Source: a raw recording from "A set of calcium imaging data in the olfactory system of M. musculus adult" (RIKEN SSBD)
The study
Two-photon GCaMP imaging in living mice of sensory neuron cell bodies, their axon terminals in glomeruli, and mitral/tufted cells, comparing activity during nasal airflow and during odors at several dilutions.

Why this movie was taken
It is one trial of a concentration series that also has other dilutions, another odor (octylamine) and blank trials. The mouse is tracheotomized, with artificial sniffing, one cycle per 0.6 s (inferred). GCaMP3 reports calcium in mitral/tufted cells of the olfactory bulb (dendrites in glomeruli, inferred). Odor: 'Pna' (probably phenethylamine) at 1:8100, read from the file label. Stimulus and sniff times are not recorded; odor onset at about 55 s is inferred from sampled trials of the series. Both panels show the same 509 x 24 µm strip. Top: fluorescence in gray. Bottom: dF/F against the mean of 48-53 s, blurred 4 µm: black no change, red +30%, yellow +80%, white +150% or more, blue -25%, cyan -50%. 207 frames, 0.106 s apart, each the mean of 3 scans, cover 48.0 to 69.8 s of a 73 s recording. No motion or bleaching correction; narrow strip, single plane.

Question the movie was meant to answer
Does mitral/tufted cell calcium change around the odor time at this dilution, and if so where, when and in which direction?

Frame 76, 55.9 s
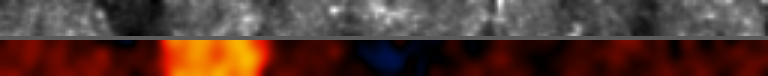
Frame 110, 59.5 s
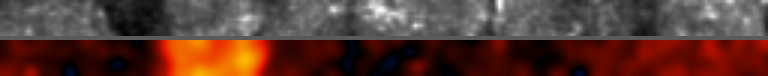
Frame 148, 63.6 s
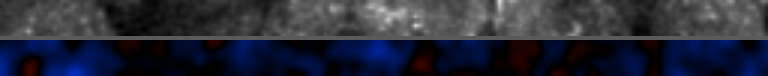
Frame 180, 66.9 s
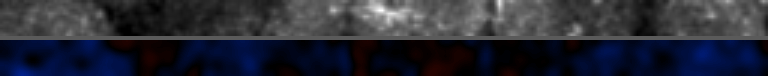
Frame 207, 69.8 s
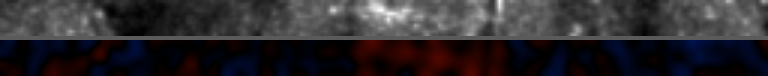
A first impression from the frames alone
Sharp calcium burst at presumed odor offset, in dendrites that responded only weakly during the odor. The mitral/tufted dendrites at the far end were raised only about 15% during the odor. They jumped from about 12% to about 55% within roughly 0.3 s, just as the recruited glomerulus lost its drive, and a weaker second rise followed one sniff later (measured in the notes; at 61.7 s the far end is strongly raised while the recruited zone is nearly dark). The burst exceeds anything these dendrites did during the odor. Its timing across two sniffs suggests airflow still gates it. Possible causes are release from inhibition, intrinsic rebound, high-affinity receptors coming out of depolarization block or antagonism as concentration falls, or a valve or contaminant transient. The notes report the burst at 1:100 and 1:300 and not in a blank trial.

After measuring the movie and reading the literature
Some smell-relay dendrites fire hardest as odor ends
In one mouse's smell-processing center, one stretch of presumed output-neuron branches gave its largest calcium burst on the single artificial sniff when an amine odor went away, in 3 of 3 trials with that odor but not in 1 blank trial or 1 trial with a different amine; the cause is untested.

As an amine odor leaves the nose, one end of this strip of presumed mitral/tufted dendrites answers more strongly than at any time while the odor was present. The cause cannot be tested with these files: odor concentration and valve times were not recorded, odor duration was not varied, and neither sensory axons nor inhibition was examined.

What is seen is firm for its size. In 3 of 3 trials with this odor (1:100, 1:300, 1:8100), the offset sniff gave the largest rise of the whole movie in both the far tuft and the patch beside it. In the main movie the far tuft went from 23% to 104% in 0.3 s, against an in-odor peak of 51%. None of 175 other far-tuft sniffs in five movies rose above 49, while the three offset sniffs rose 67-81. The patch margin is thinner: an octylamine onset sniff reached 65, similar to two of its three offset rises. The blank and the octylamine trial showed no offset burst, the latter tested at its own later offset.

Processing does not explain it. The left and middle of the strip kept their ordinary rhythm, both halves of the strip show the burst, and the tissue did not move. Averaging three scans limits timing to 0.1 s, so no finer latency is claimed.

The burst lies on the pre-odor sniff grid, on the sniff when the recruited glomerulus gives only a residual response. It therefore appears to accompany falling odor, with airflow still gating it. On the first odor sniff the same dendrites stayed near baseline (6, 2, -1%), suggesting that recent history matters. Against this, their second odor sniff in the main movie was their strongest in-odor rise (49), so a preference for intermediate odor is not excluded.

My leading explanation, at about 40%, is that odor both drives and restrains these dendrites and that the restraint fades first. Restraint is inferred, since calcium is raised during the odor. Slow block or antagonism at the receptors (30%) and a delivery transient specific to this odor (20%) remain open. The blank's small bump near presumed onset and its later lasting dip in the same region are unexplained.

The nearest known work describes mitral/tufted units that code concentration change, nearly all firing less on a decrement (PMC6397952), and juxtaglomerular cells with true offset responses (PMC3578271). What may be new is such a burst in presumed mitral/tufted glomerular dendrites, resolved to one sniff at three dilutions. The source paper could not be read and may plot it. The evidence is one mouse and one field, with one trial per condition.

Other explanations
1. Receptor or sensory-axon origin: slow recovery from depolarization block, or antagonism/inhibition fading with concentration: 30%. For: the burst sits on a residual-odor sniff; the raised second-sniff response in the main movie fits an intermediate optimum. Against: in-odor response is not clearly greater at 1:8100 than 1:100 (29.6 versus 24.9%, with 19.5% at 1:300), and no equal burst occurs while odor rises.
2. Delivery transient at valve closure (extra Pna or contaminant): 20%. For: no concentration record; recruited glomerulus may be saturated; the blank has a far-tuft bump at 55.4 s (22%; rise 38 versus 18±5), then stays at -10%, so these units may sense a switch. Against: 0 of 2 non-Pna trials show it at offset; left and mid, raised by 1:8100 and unsaturated, do not rise.
3. Intrinsic post-inhibitory rebound in clean air: 7%. Against: no preceding fall below baseline; occurs on a residual-odor sniff.
4. Motion, averaging, color scale or other processing: <2%.
5. Airflow or sniff change: <2%; left and mid keep their rhythm.
Release from just any strongly active neighbour is weakened: with octylamine a large zone (about 175-390 um) next to these units ends without a burst (1 trial).

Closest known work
NEAREST: PMC6397952 (opened in passages): M/T units in awake mice coding sniff-to-sniff concentration change; adaptation or circuit mechanisms proposed. Same: one-sniff, history-dependent. Differs: spikes, concentration steps; 46/49 change responses rose to increments and fell to decrements, so a rise on a decrement is the uncommon sign.
PMC3578271 (opened in passages): juxtaglomerular cells with calcium OFF responses, confirmed by varying odor duration. Same: OFF calcium burst. Differs: juxtaglomerular cells, not M/T dendrites; passages show no sniff alignment across dilutions.
LEFT AS NEW: an OFF burst in presumed M/T glomerular dendrites, resolved to one artificial sniff, at three dilutions.
PMC8127944 (passages): M/T glomerular imaging; mentions rebound in tufted cells after inhibition; no offset burst in passages read.
PMC3610170 (passages): apparent offset responses of M/T glomeruli from sniff bursts in awake mice; not applicable under fixed artificial sniffs.
PMC8059884, PMC8578712 (passages): diverse glutamate drive to M/T dendrites; no OFF burst in passages read.
PMC7335155, PMC8085013 (word search only), PMC5517565 (word search only): no match. PMC7073388 (one passage): phenylethylamine imaging methods.

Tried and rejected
Frame duplication, saturation, motion: rejected. Global brightness or airflow surge: rejected by left and mid. Averaging: each frame is the mean of 3 scans (0.106 s) and the color panel is blurred 4 um; these can hide sub-frame timing and soften borders but cannot create a 0.3-s burst in one region, seen in the gray panel and both strip halves. The 48-69.8 s excerpt contains the whole event; raw unaveraged scans were not available. dF/F size depends on offset treatment, so only ratios are relied on. Phase-lag evidence for restraint: withdrawn. First-sniff argument: weakened by the second-sniff rise. My first octylamine test used the Pna offset time; redone at 62.23 s, still negative. 'Second burst': reduced to a shoulder. Separate identity of patch and far tuft: supported only by their different octylamine onset (64 versus 31%). Literature searches ran out.

